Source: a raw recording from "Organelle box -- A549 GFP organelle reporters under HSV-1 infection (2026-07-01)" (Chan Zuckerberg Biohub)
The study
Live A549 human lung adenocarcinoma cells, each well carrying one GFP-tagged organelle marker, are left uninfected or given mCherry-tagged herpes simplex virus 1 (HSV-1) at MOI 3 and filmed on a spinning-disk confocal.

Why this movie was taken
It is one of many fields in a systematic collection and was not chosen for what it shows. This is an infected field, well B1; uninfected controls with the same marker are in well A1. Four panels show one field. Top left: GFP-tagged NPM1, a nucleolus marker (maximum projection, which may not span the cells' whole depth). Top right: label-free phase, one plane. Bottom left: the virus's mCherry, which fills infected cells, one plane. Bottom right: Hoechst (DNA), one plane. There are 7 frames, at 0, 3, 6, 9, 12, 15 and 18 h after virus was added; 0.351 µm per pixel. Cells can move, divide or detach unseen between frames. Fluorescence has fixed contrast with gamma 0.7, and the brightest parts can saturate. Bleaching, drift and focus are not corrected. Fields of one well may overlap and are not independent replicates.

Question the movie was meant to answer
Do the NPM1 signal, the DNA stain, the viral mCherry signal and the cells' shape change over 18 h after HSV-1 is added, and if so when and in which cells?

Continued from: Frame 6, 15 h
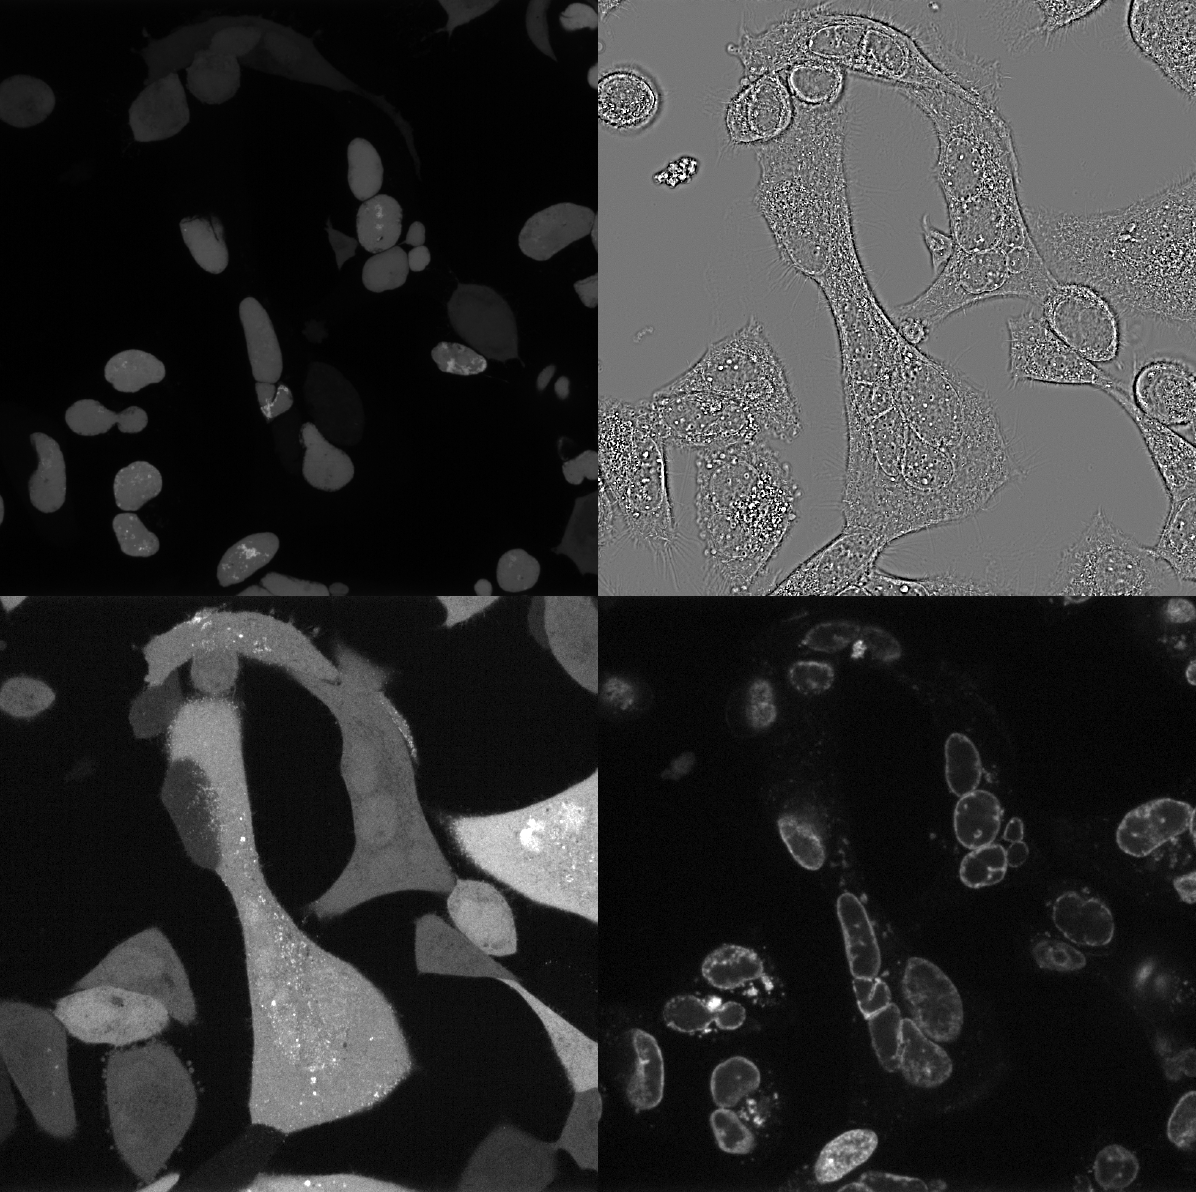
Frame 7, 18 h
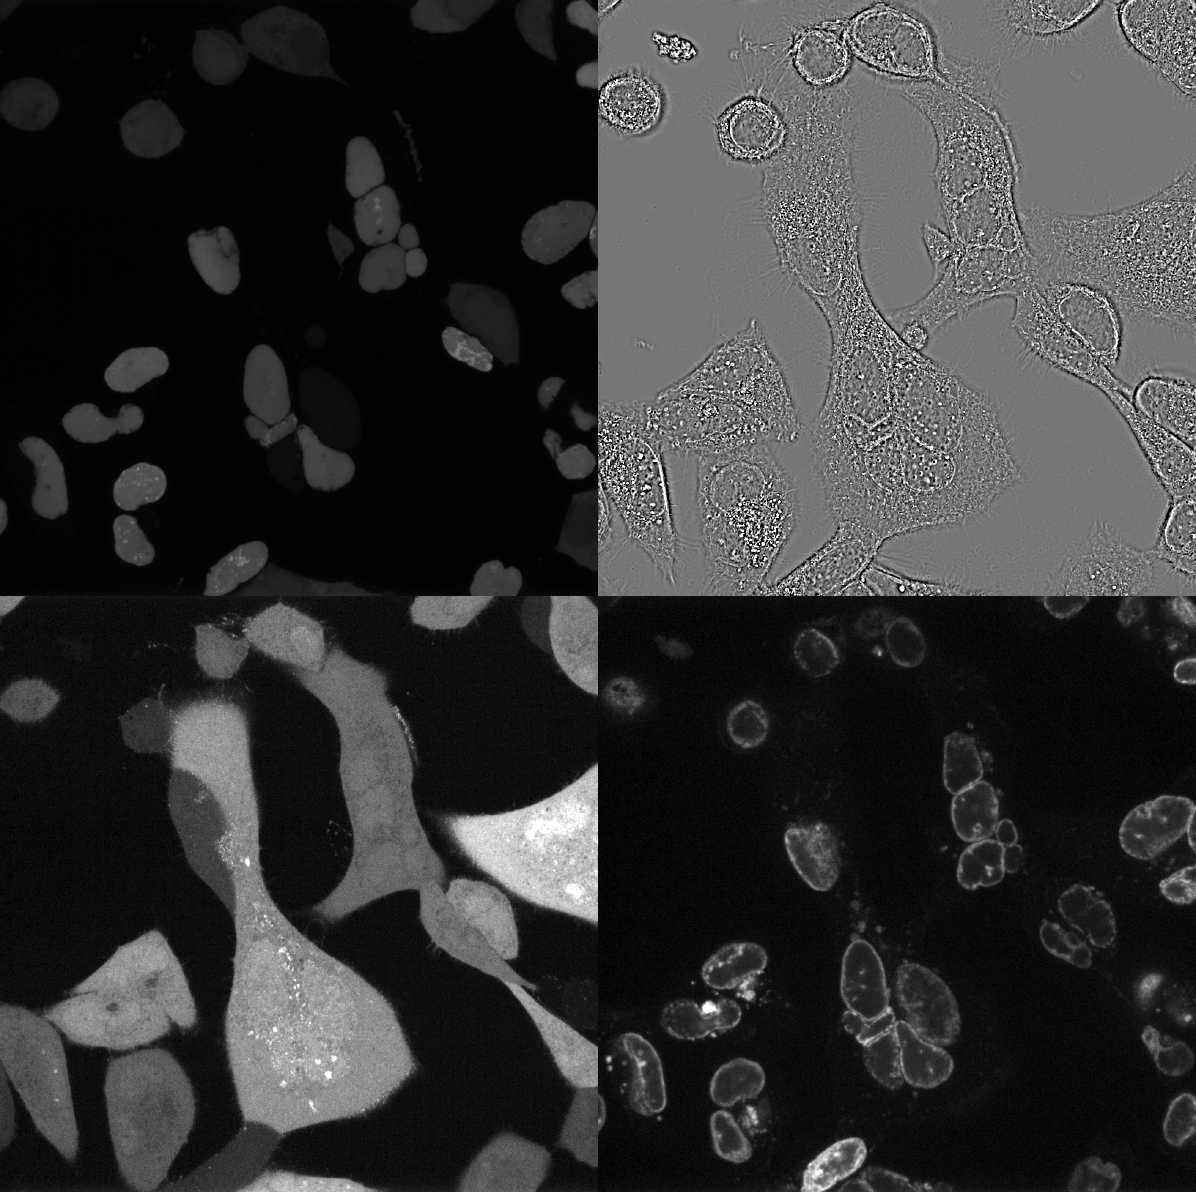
A third syncytium has probably formed while late-infected cells lose adhesion. At the lower left, the dumbbell-nucleus cell and its dimmer neighbour, separated by a roughly twofold mCherry step at 15 h, now share nearly uniform mCherry, as expected if a fusion pore let their cytoplasm mix; the separate cell below them brightened only slightly. Fusion remains selective: the flank cell still keeps its step against the large syncytium.

In that syncytium, the nuclei have packed into a rosette, the elongated one shorter and broader, with puncta lined up between them, perhaps on membranes gathered around a shared microtubule-organizing centre.

The arched cell has retracted into a compact body, leaving mCherry-positive fragments on its old footprint. Its diffuse GFP and Hoechst rim persist, so it has not visibly lysed. NPM1 has also spilled through a strongly mCherry-positive cell at the bottom edge, where it was nuclear at 15 h.

Late nuclei are catching up. The neighbouring bottom-edge nucleus now has rimmed chromatin and scattered NPM1 patches instead of a compact nucleolus, supporting delayed rather than limited infection. Uninfected wells at 18 h keep dense nucleoli, unrimmed chromatin and spread, still-dividing cells, so imaging stress alone does not explain these changes.

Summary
HSV-1 delivers its genome to the nucleus, where its gene cascade diverts transcription and replication compartments displace host chromatin. At 0 h, A549 nuclei held dense NPM1-rich nucleoli. By 3 h most nucleoli had frayed and NPM1 had spread through the nucleoplasm, with no detectable mCherry. mCherry appeared in some cells at 6 h, when the first nuclei had Hoechst-poor interiors and bright rims, probably marking expanding compartments. Cells also retracted. By 9 h two groups of cells had apparently fused, probably through viral glycoproteins made by infected cells, and mCherry had risen strongly. From 12 h, GFP filled the bodies of several infected cells although Hoechst rims persisted, suggesting leaky envelopes, altered transport or NPM1 export. By 15 h more late expressers had brightened. By 18 h the arched cell had retracted, another pair had probably fused, the central nuclei formed a rosette, and even the bottom-edge nucleus, the clearest late holdout, had rimmed chromatin and scattered NPM1.

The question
Yes, all four change, but without synchrony. NPM1 changes first, in most nuclei by 3 h; dense nucleoli persist in a few, with one near the bottom edge lasting to 15 h. Hoechst becomes rimmed from 6 h and widely by 15–18 h. mCherry is absent at 0 and 3 h, patchy at 6 h, much stronger at 9 h, and present in most cells by 15 h. Cells retract and round by 6 h, and fuse by 9 h. The 6, 9 and 15 h frames show the sequence best. In two fields of uninfected well A1, nucleoli stay dense, chromatin does not become widely rimmed, mCherry stays at background and cells stay spread and divide through 18 h, while a second infected field repeats the sequence. Infection is therefore the likely cause, even of changes before mCherry, though the molecular steps are not reported and each condition is one well. Three-hour gaps hide cell identities and exact onsets.

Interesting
One nucleus in the central syncytium empties of NPM1-GFP while its neighbours do not. It falls about sevenfold from 9 to 15 h, to the level of the huge nucleus, which was dim from 0 h; the others lose about 10–40%. NPM1 normally shuttles between nucleus and cytoplasm (PMC7402337), so sharing would be expected. A local envelope leak, export or restricted import could explain it. Fairly sure of the loss, less of the cause. Photobleach one nucleus and follow recovery in uninfected and infected fused cells.

Loss of NPM1's nuclear confinement does not track mCherry. The strongest expresser keeps GFP mainly nuclear at 18 h, whereas dimmer, compact cells do not. The arched cell lost confinement while still spread, so rounding is not required. Leakage, export or cell stress could explain this. Moderately sure; projection blurs thick cells. Test with an inert NLS reporter, lamin imaging and an export inhibitor.

Fusion is selective: the flank cell keeps its mCherry step against the syncytium from 9 to 18 h. It may lack receptor or a permissive membrane state. Fairly sure it stays unmixed, unsure why. Stain nectin-1 and glycoproteins, image membranes every few minutes, and block gD or gH/gL.

